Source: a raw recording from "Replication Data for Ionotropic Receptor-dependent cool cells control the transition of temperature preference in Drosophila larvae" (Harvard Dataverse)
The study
The authors ask how low-temperature sensing contributes to temperature preference in Drosophila larvae of different ages, using behaviour on thermal gradients, optogenetics, antibody staining and calcium imaging of the dorsal organ cool cells (DOCCs), three sensory neurons per side, each with a dendrite bulb.

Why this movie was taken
It is one of 21 recordings made to compare DOCC calcium at 72 and 120 h after egg laying. This is the head of a live 72 h (early third-instar) larva, Ir21a-Gal4;UAS-GCaMP6m, held in PBS between slide and coverslip. Grey is GCaMP6m in DOCCs (brighter = more calcium), plus background, probably cuticle/tissue autofluorescence; not all DOCCs need be in view. Nominal protocol: about 26 °C for 30 s, then cooling towards 14 °C at 30-60, 90-120 and 150-180 s (about frames 13-26, 38-51, 63-76), each followed by 30 s rewarming. This recording's temperature trace is unknown; timing may be off by several seconds. 87 frames, 2.41 s apart, 0-207.5 s; 0.298 µm/pixel. Each frame is a maximum z-projection (inferred), lightly blurred, with fixed contrast. There is no motion correction: movement and focus shifts can also change brightness.

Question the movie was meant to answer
Does DOCC fluorescence change during the temperature cycles, and if so when, where and how consistently?

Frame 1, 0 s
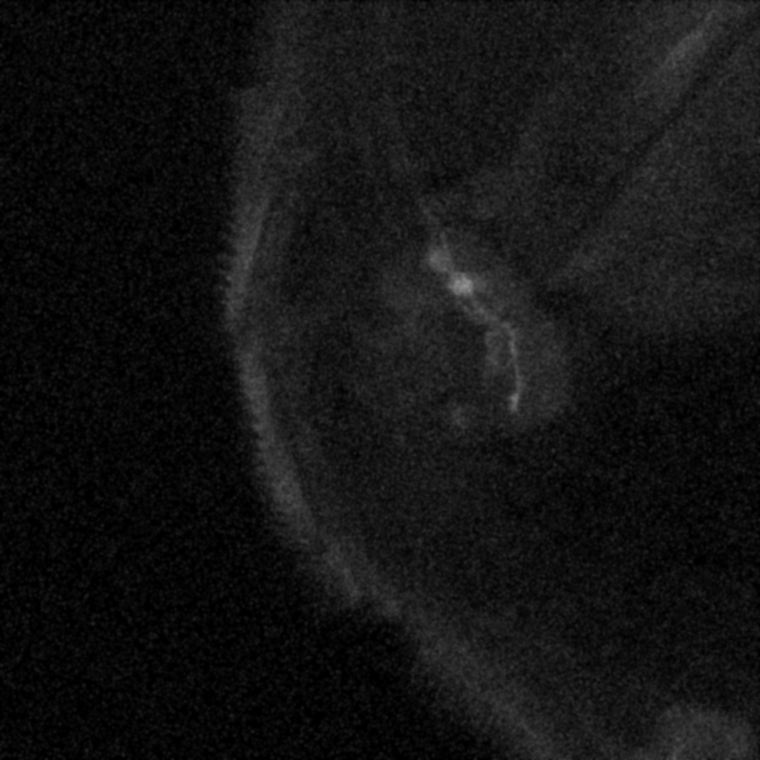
The dorsal organ cool cells (DOCCs) are in their starting state at what should be the warm baseline of about 26 °C, so this frame is the reference for the cooling steps. Each DOCC has a cell body in the dorsal organ ganglion, a dendrite ending in a bulb that lies inside the head and carries the receptors (PMC4851551, PMC5052030), and an axon carrying its signal to the brain. Earlier work showed that cooling excites these neurons and warming quiets them, through the ionotropic receptors Ir21a, Ir25a and Ir93a. Depolarisation then lets calcium in, which GCaMP6m reports. The three cells are not alike: on slow cooling from 33 °C, two A-type DOCCs switch on near 32 °C and one B-type near 26 °C (PMC11459462). A 26 °C baseline may therefore not be full silence.

Two adjoining cell bodies stand out only modestly from the surrounding tissue, one brighter than the other. That difference could reflect resting calcium, reporter expression or depth, and one frame cannot separate these. Fine neurites leave them, with at least two strands running together before diverging. The longer one ends in a small bright swelling, probably a dendrite bulb; the fainter process on the opposite side is probably an axon. A third DOCC is not clearly resolved, though an isolated faint spot might be another bulb. The spiny cuticle outlines the head and gives a reference for spotting movement.

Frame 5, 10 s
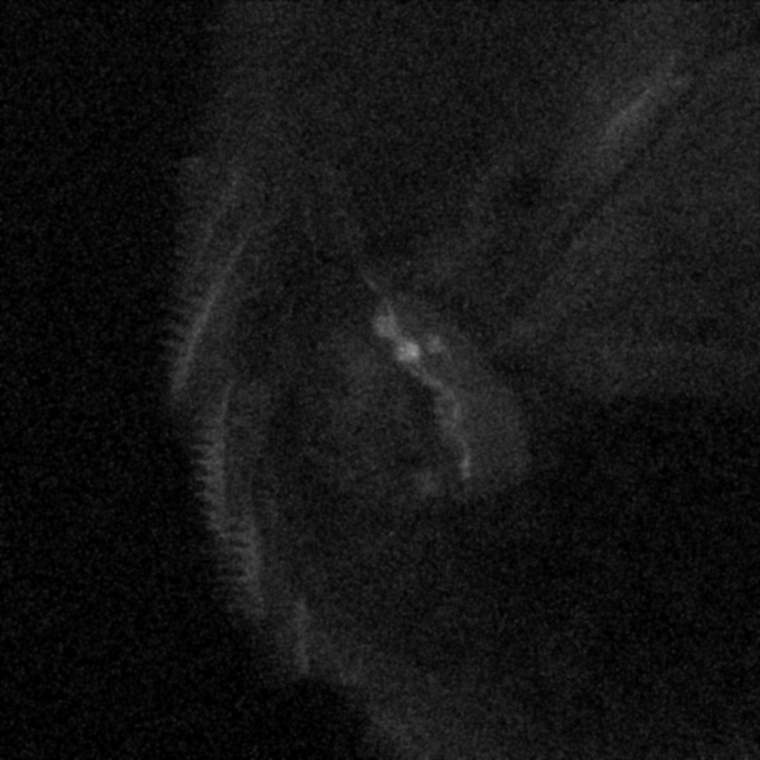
The DOCCs still appear to be at warm rest while the living larva moves its head. The two original cell bodies keep about the same brightness and rank order, with no shared calcium rise, as expected about 20 s before the nominal first cooling.

The ganglion and its neurites shift together with the head, and the cuticle rearranges into overlapping spiny folds, so this is tissue movement, probably from body-wall muscles, and not growth of the neurons. From about 2 s a smaller, dimmer cell body becomes distinct beside the brighter one, and it stays visible. This is probably the third DOCC, which the first note could not resolve. Rotation or a focus shift most likely exposed it; a calcium rise in that cell alone is possible but less likely.

The putative axon also becomes clearer, whereas the dendrite strands overlap more and the bulb looks slightly weaker. These opposite changes fit tilting better than a signalling response, so the bulb's baseline is less secure than that of the cell bodies.

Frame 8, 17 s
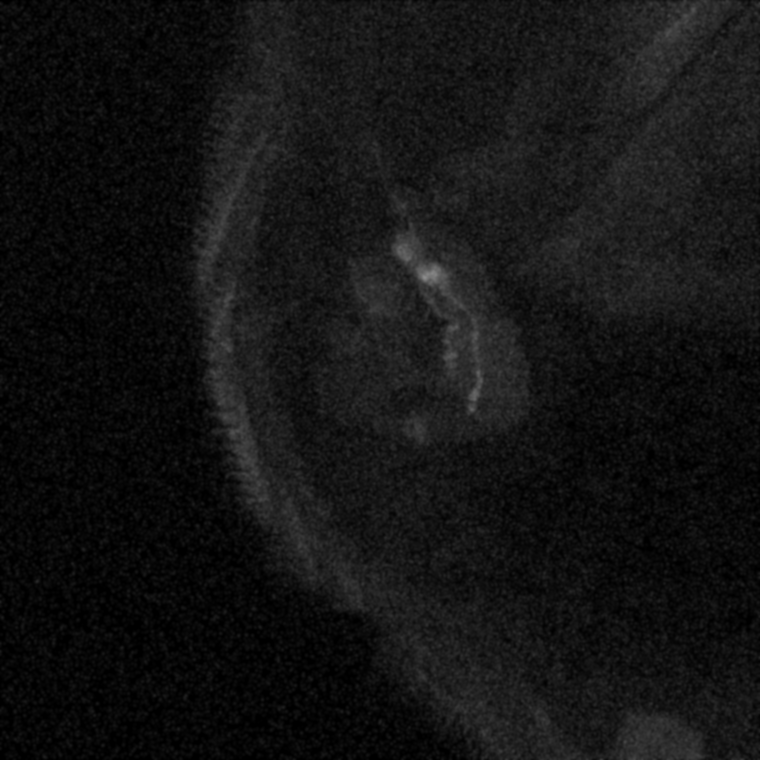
The DOCCs still show no convincing calcium rise, as expected at the warm baseline; what changes is their orientation as the larva turns its head. The ganglion, neurites and surrounding tissue travel together, mostly between 12 and 14 s, while the folded cuticle opens into a smoother curve. The two main cell bodies keep their rank order, with only small brightness changes during the movement.

The probable third DOCC draws close to the brighter cell at 12 s and can no longer be separated from it by 14 s. Overlap or loss of focus explains this better than a drop in calcium, which strengthens the earlier view that rotation exposed this cell. The same turn separates two dendrite strands: the longer one again ends in a distinct swelling, the probable bulb, and the shorter one fades before any clear ending. The shorter strand looks wavy at 17 s, perhaps because it is slack, or because the head moved between z-planes. The isolated faint spot stays near the bulb, but its identity remains uncertain.

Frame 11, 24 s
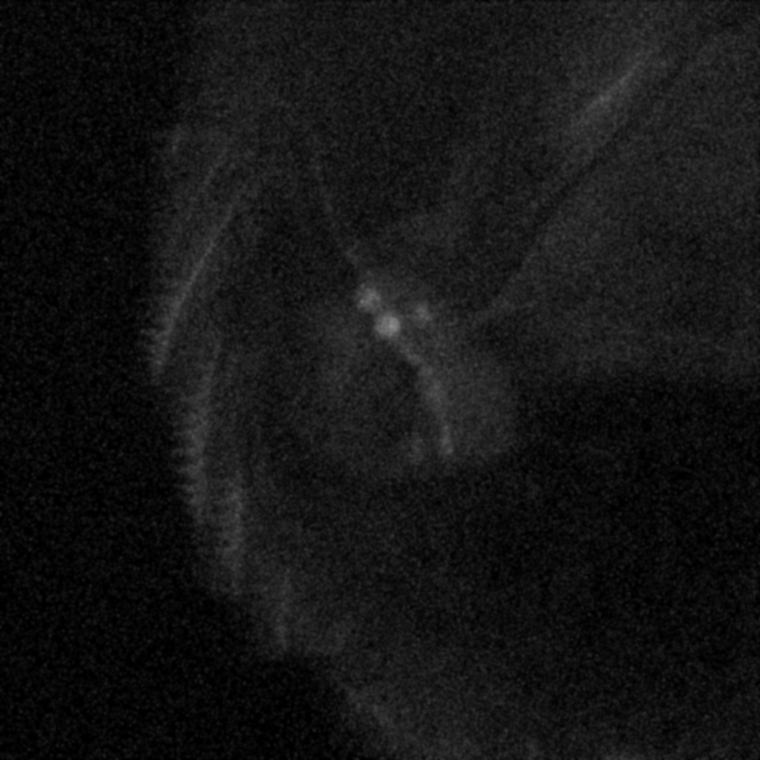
The DOCCs still look at rest, and the larva rolls its head back towards its earlier orientation, slowly at first and fastest between 22 and 24 s. The cuticle buckles again into overlapping spiny folds as the ganglion and its neurites are carried along. The two main cell bodies keep their rank order with no clear shared rise.

The probable third DOCC starts to emerge beside the brighter cell at 19 s and stands apart by 24 s. Its return along with the folds, while its neighbours stay steady, supports the view that rotation had hidden it and that its calcium had not dropped. As it separates, the two dendrite strands merge into one blurred bundle and the probable bulb loses contrast, so the same roll that exposes the cell bodies hides the dendrites. The isolated spot also dims and now lies closer to the bulb, as expected if the two sit at different depths; it could be a second bulb. All three cell bodies can now serve as a baseline just before the nominal cooling, but the bulb cannot.

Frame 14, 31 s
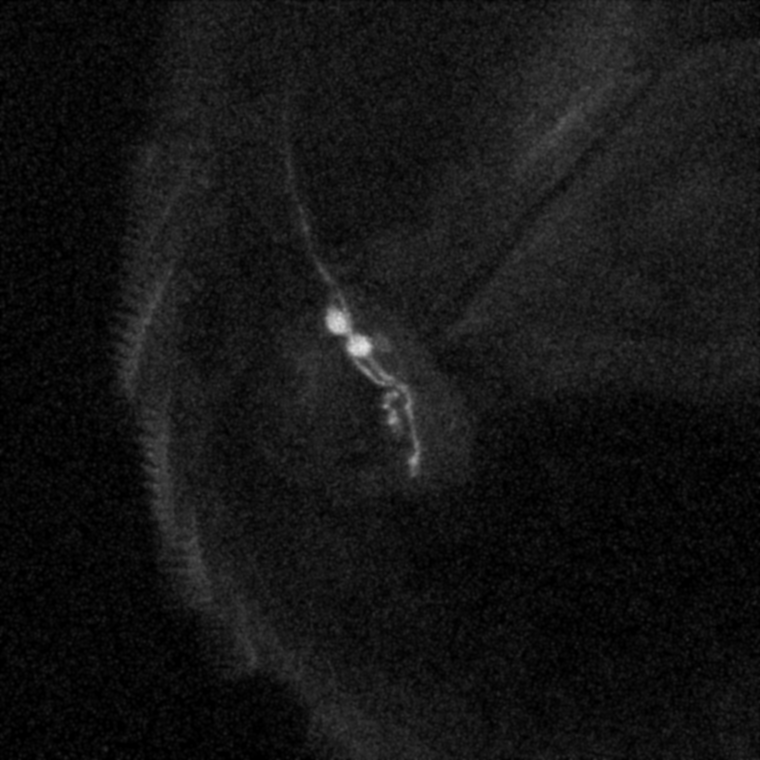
Two DOCCs now appear to be activated: GCaMP6m rises sharply in both main cell bodies between 29 and 31 s, together with their dendrites, the probable bulb and the putative axon. The nominal cooling begins at 30 s, so cold-evoked depolarisation and calcium entry are the likely cause, although without the temperature trace the match is only approximate. The previously dimmer cell rises more and now nearly equals its neighbour, so the baseline difference did not predict response size.

The head was still shifting and the neurites were already sharpening by 29 s, so better focus probably adds to the gain. Focus alone fits poorly, because the cuticle and surrounding tissue do not brighten alongside the neurons. Two dendrites now separate clearly, the shorter one coiling into bright beads, perhaps because it is slack.

The third cell body is still resolved beside its neighbour and has not brightened at all. That does not count against its being a DOCC. Each organ has two A-type cells that tend to respond at about the same time and one slower B-type cell that needs more cooling (PMC11459462), so the two bright cells are probably the A-type pair and the dim one the B-type. The isolated spot fades just as the neurons brighten, which a DOCC bulb should not do unless it left focus.

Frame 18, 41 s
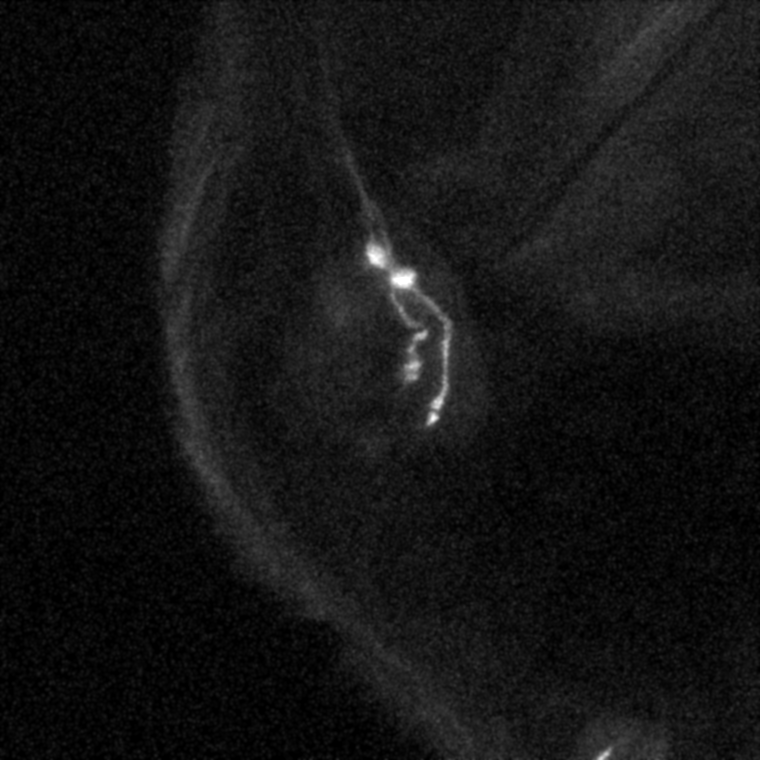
Both main DOCCs stay strongly activated, with GCaMP6m climbing further from 31 to about 36 s and then holding high, as expected for cold-evoked calcium entry during continued cooling. Both bodies come close to the top of the display range, so their relative sizes can no longer be ranked. The longer dendrite's bulb keeps gaining signal, and its tip is brightest at 39-41 s.

The third DOCC lags. At 34 s its body is still resolved and no brighter than at rest, although its neighbours are near their peak, so this cell switches on at least several seconds later or needs a lower temperature. That fits a B-type DOCC. Its body merges with its neighbour by 36 s, probably through rotation, and cannot be read after that.

The larva rolls its head again, smoothing the cuticle and spreading the dendrites much as at 17 s. The neurons were far dimmer in that similar pose, which strengthens the case for a real calcium rise, though focus may still affect its size, especially at the bulb. The shorter dendrite uncoils into a kinked process with a swollen end, probably a second bulb, and two axon-like strands now leave the cell bodies, consistent with one per neuron. A bright process appears by 41 s in a rounded tissue at the field's edge, perhaps the opposite dorsal organ; in a similar position at 17 s that tissue held no bright process.

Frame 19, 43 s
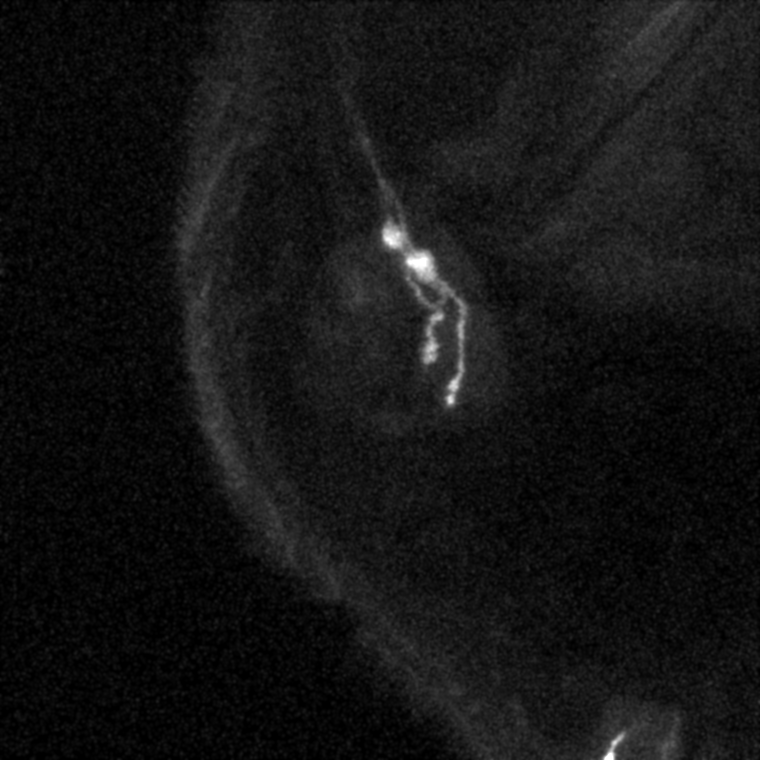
Both main DOCCs remain strongly activated about 13 s into the nominal cooling, and the third is probably switching on now. The brighter cell body gains a lobe on its dendrite side, and a short strand appears between the base of the longer dendrite and the kink of the shorter one. No such strand was visible from 36 to 41 s in a nearly identical pose, so it is better read as a third dendrite filling with calcium than as one merely uncovered. The shorter process would then hold two dendrites running together, one from the third cell. The lobe is much brighter than that cell was when last resolved, at 34 s. The delay of about 12 s behind its neighbours is what a B-type DOCC would show, though overlap prevents an exact time.

The two main cell bodies, their dendrites and the axon-like strands stay high. Any dip since 41 s is tiny and comes as the head shifts, so it is not evidence that calcium is falling.

The process at the field's edge comes further into view, still bright, within its own rounded tissue, which fits the opposite dorsal organ.

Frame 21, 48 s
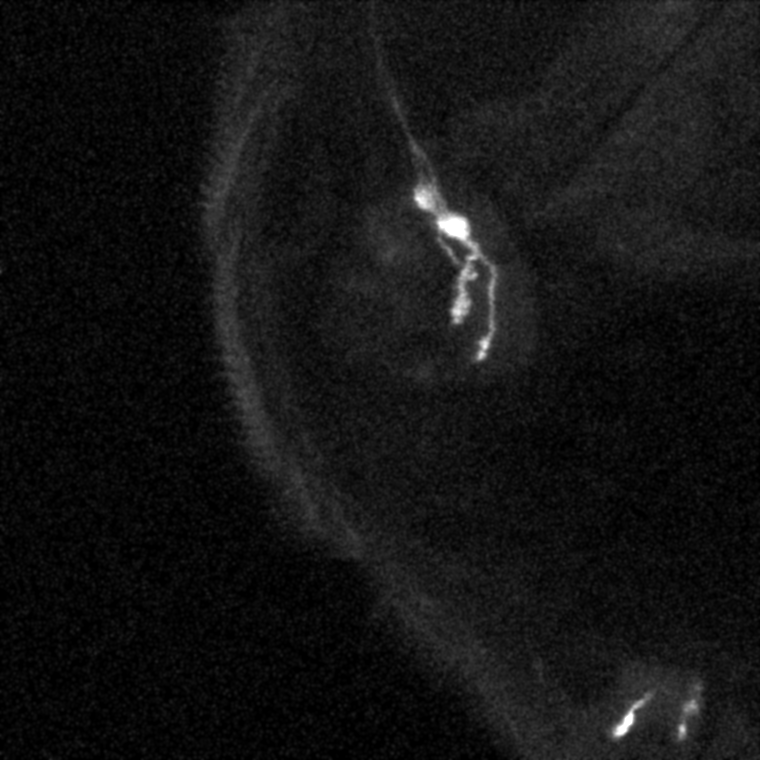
Calcium stays high in the DOCCs about 18 s into the nominal cooling, so the response is sustained and not a brief onset spike. GCaMP6m holds in the dendrites and in the body next to the dendrites, while the other cell body and the long dendrite's tip look slightly dimmer by 48 s. Those dips come during another head shift and are not shared by all compartments, so focus or tilt explains them at least as well as falling calcium.

The third DOCC is now clearly active. At 46 s the brighter body resolves into two strongly fluorescent lobes, the lower one feeding a strand into the shorter dendrite process, before they overlap again at 48 s. That process brightens as the third cell joins and now looks like two dendrites sharing a path, which with the long one makes three.

Two bright processes with swollen ends now show in the neighbouring rounded tissue, probably dendrites and bulbs of the opposite dorsal organ. Part of that tissue was in view at 0-22 s, once in nearly the same position as at 41 s, with no such brightness. A bilateral response is therefore likely, although depth may have differed.

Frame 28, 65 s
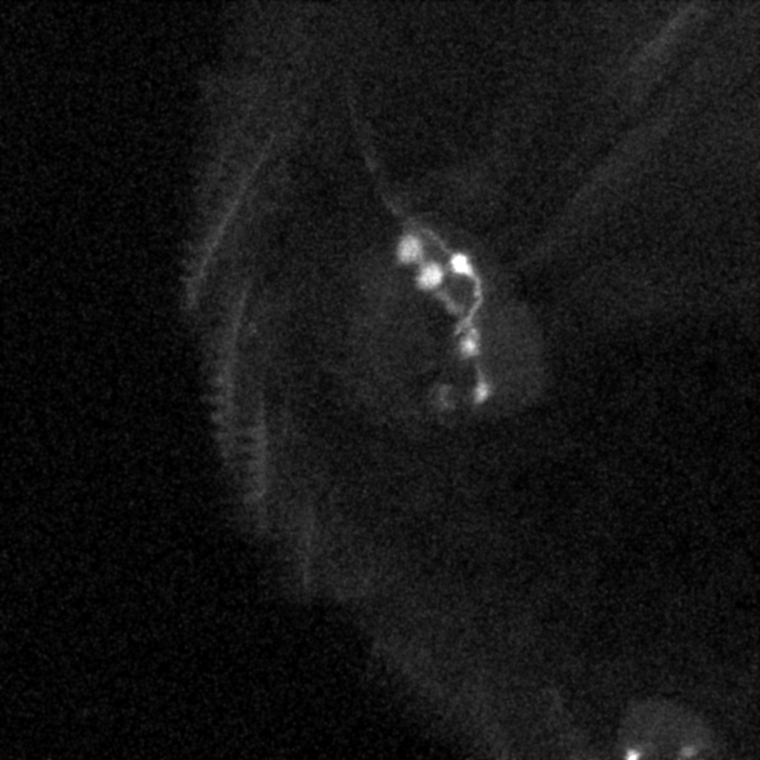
All three DOCCs hold high calcium through the nominal end of cooling, so the third cell does take part in the active state. As the larva slowly turns its head, the brighter lobed mass opens between 51 and 53 s into two bodies, and by 65 s three strongly fluorescent cell bodies stand apart. This happens as the cuticle folds again, much as at 24 s, when the third body was visible but dim. A real calcium rise is therefore likely. Because that cell was resolved and dim at 31-34 s but saturates the display now, its earlier dimness reflected a later onset, and neither unresponsiveness nor poor focus.

The separation shows the bipolar layout: the smallest, brightest body has an axon-like strand rejoining the bundle and a dendrite from its opposite pole, which meets its neighbours' dendrites and turns into the shorter path. Having the shorter dendrite is also typical of the B-type DOCC (PMC11459462).

About 5 s into nominal rewarming there is no clear switch-off. Neurites and two bodies soften between 63 and 65 s, but they also blur during a faster head shift, so an early calcium fall remains only possible. A hazy spot near the long dendrite's bulb reappears, perhaps the earlier isolated one, still unidentified.

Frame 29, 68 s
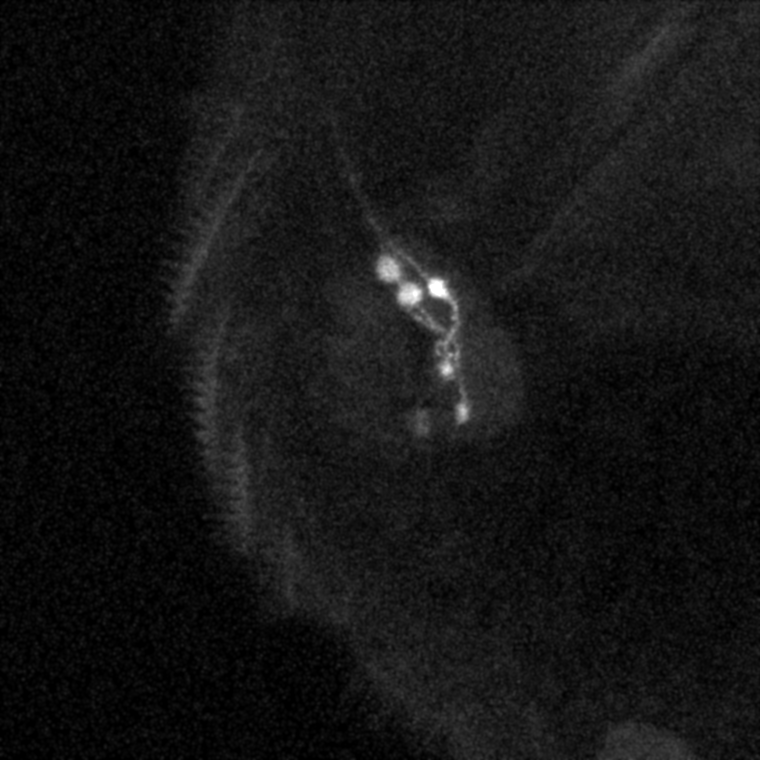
All three DOCCs still hold high calcium about 8 s into nominal rewarming, so no switch-off has begun. The neurites that softened at 65 s are sharp again at 68 s and the three cell bodies stay about as bright, so that softening was motion or focus blur and not an early calcium fall. The persistence could mean that the preparation is still cold because the real temperature lags the nominal protocol, or that calcium is slow to clear; without the trace, these cannot be separated.

The sharper view resolves two beaded dendrites running side by side from the two larger bodies, joining the smallest cell's dendrite. Beyond the junction, the processes coil into small loops above the shorter bulb, while one continues to the longer bulb. The hazy spot persists beside that bulb, but no neurite reaches it. It was visible at 0-29 s while the neurons were dim and faded as they fired, so it does not follow DOCC calcium and is unlikely to be a third bulb. The head movement carries the putative opposite organ's bright endings out of view, so their loss says nothing about calcium.

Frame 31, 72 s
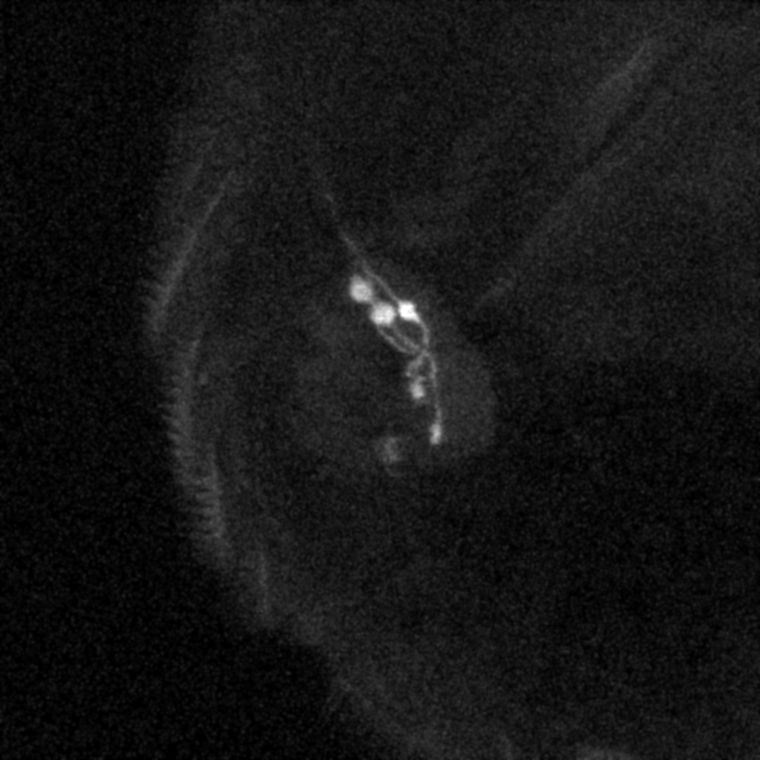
All three DOCCs still carry high calcium about 12 s into nominal rewarming, although the first small, shared decline shows by 72 s in the bodies and bulbs. In other neurons GCaMP6m usually dims within a few seconds once calcium falls, so slow indicator decay alone is an unlikely explanation for the long persistence. More probably the tissue is still cold or only just starting to warm.

The two larger bodies have also sagged slowly since their peak, most clearly the one nearest the axon, whose display brightness is down by about a quarter since 36 s. Tilt contributes, but similar cells in a sister larva that hardly moved sag too during their first cold phase, so partial adaptation, slow warming or bleaching is also possible.

The larva continues to move its head, carrying ganglion, dendrites and cuticle together. A slight turn brings the smallest cell body closer to its neighbour and spreads the two parallel dendrites apart. It also opens the small loops, leaving the long dendrite as a smoother path to its bulb. The shorter bulb falls most by 72 s, so tilt or focus probably adds to the general decline there. The hazy spot travels with the organ and so belongs to the same tissue, yet still shows no neurite.

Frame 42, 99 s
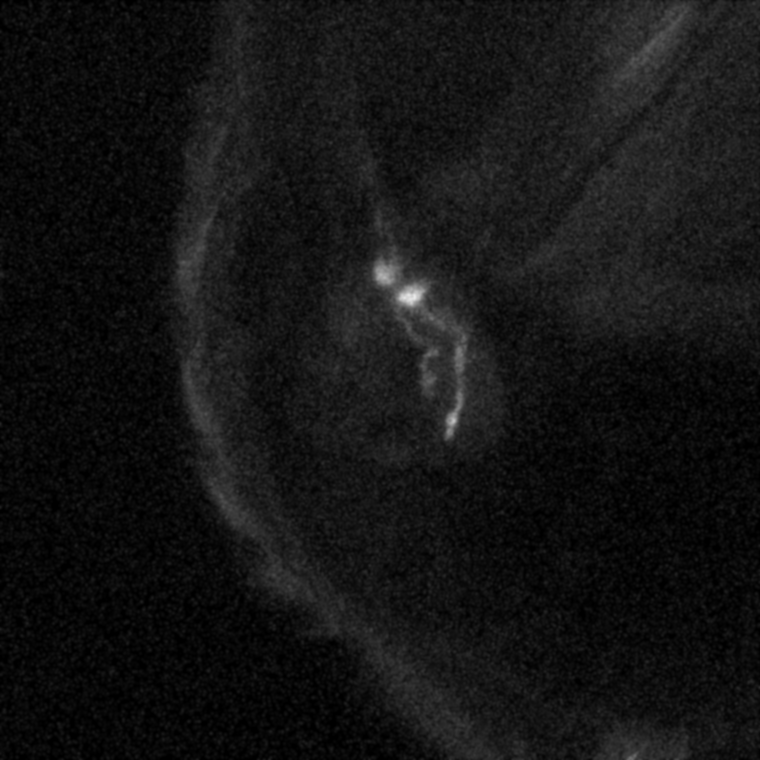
The DOCCs switch off and then fire up again, so their calcium follows a cycle. GCaMP6m starts to fall in all three cell bodies and their dendrites between 72 and 77 s, is low by 87 s and nearly matches the surrounding tissue by 94 s. The larva holds almost the same pose and the cuticle spines stay distinct, so this is best read as a real calcium drop, probably as warming closes the cold-activated receptor channels. The delay after nominal rewarming suggests that the tissue was still cold at 72 s. The three bodies halve within about a second of each other. All end below their level at 0 s, so they may have been partly active at the starting temperature.

Calcium returns cell by cell shortly after the nominal second cooling. At 96 s only the middle body, its axon and the long dendrite brighten; by 99 s the body nearer the axon and the shorter dendrite follow. The leading cell is therefore the one that owns the long dendrite, and it responds at a slightly higher temperature or faster than its partner. This recovery rules out bleaching as the main cause of the fall. The bodies are blurred at 99 s yet far brighter, so focus alone fits poorly. The third cell shows no rise at 96 s and is not separate at 99 s. The hazy spot faded later than the neurons and does not rebound, making it a less convincing DOCC bulb.

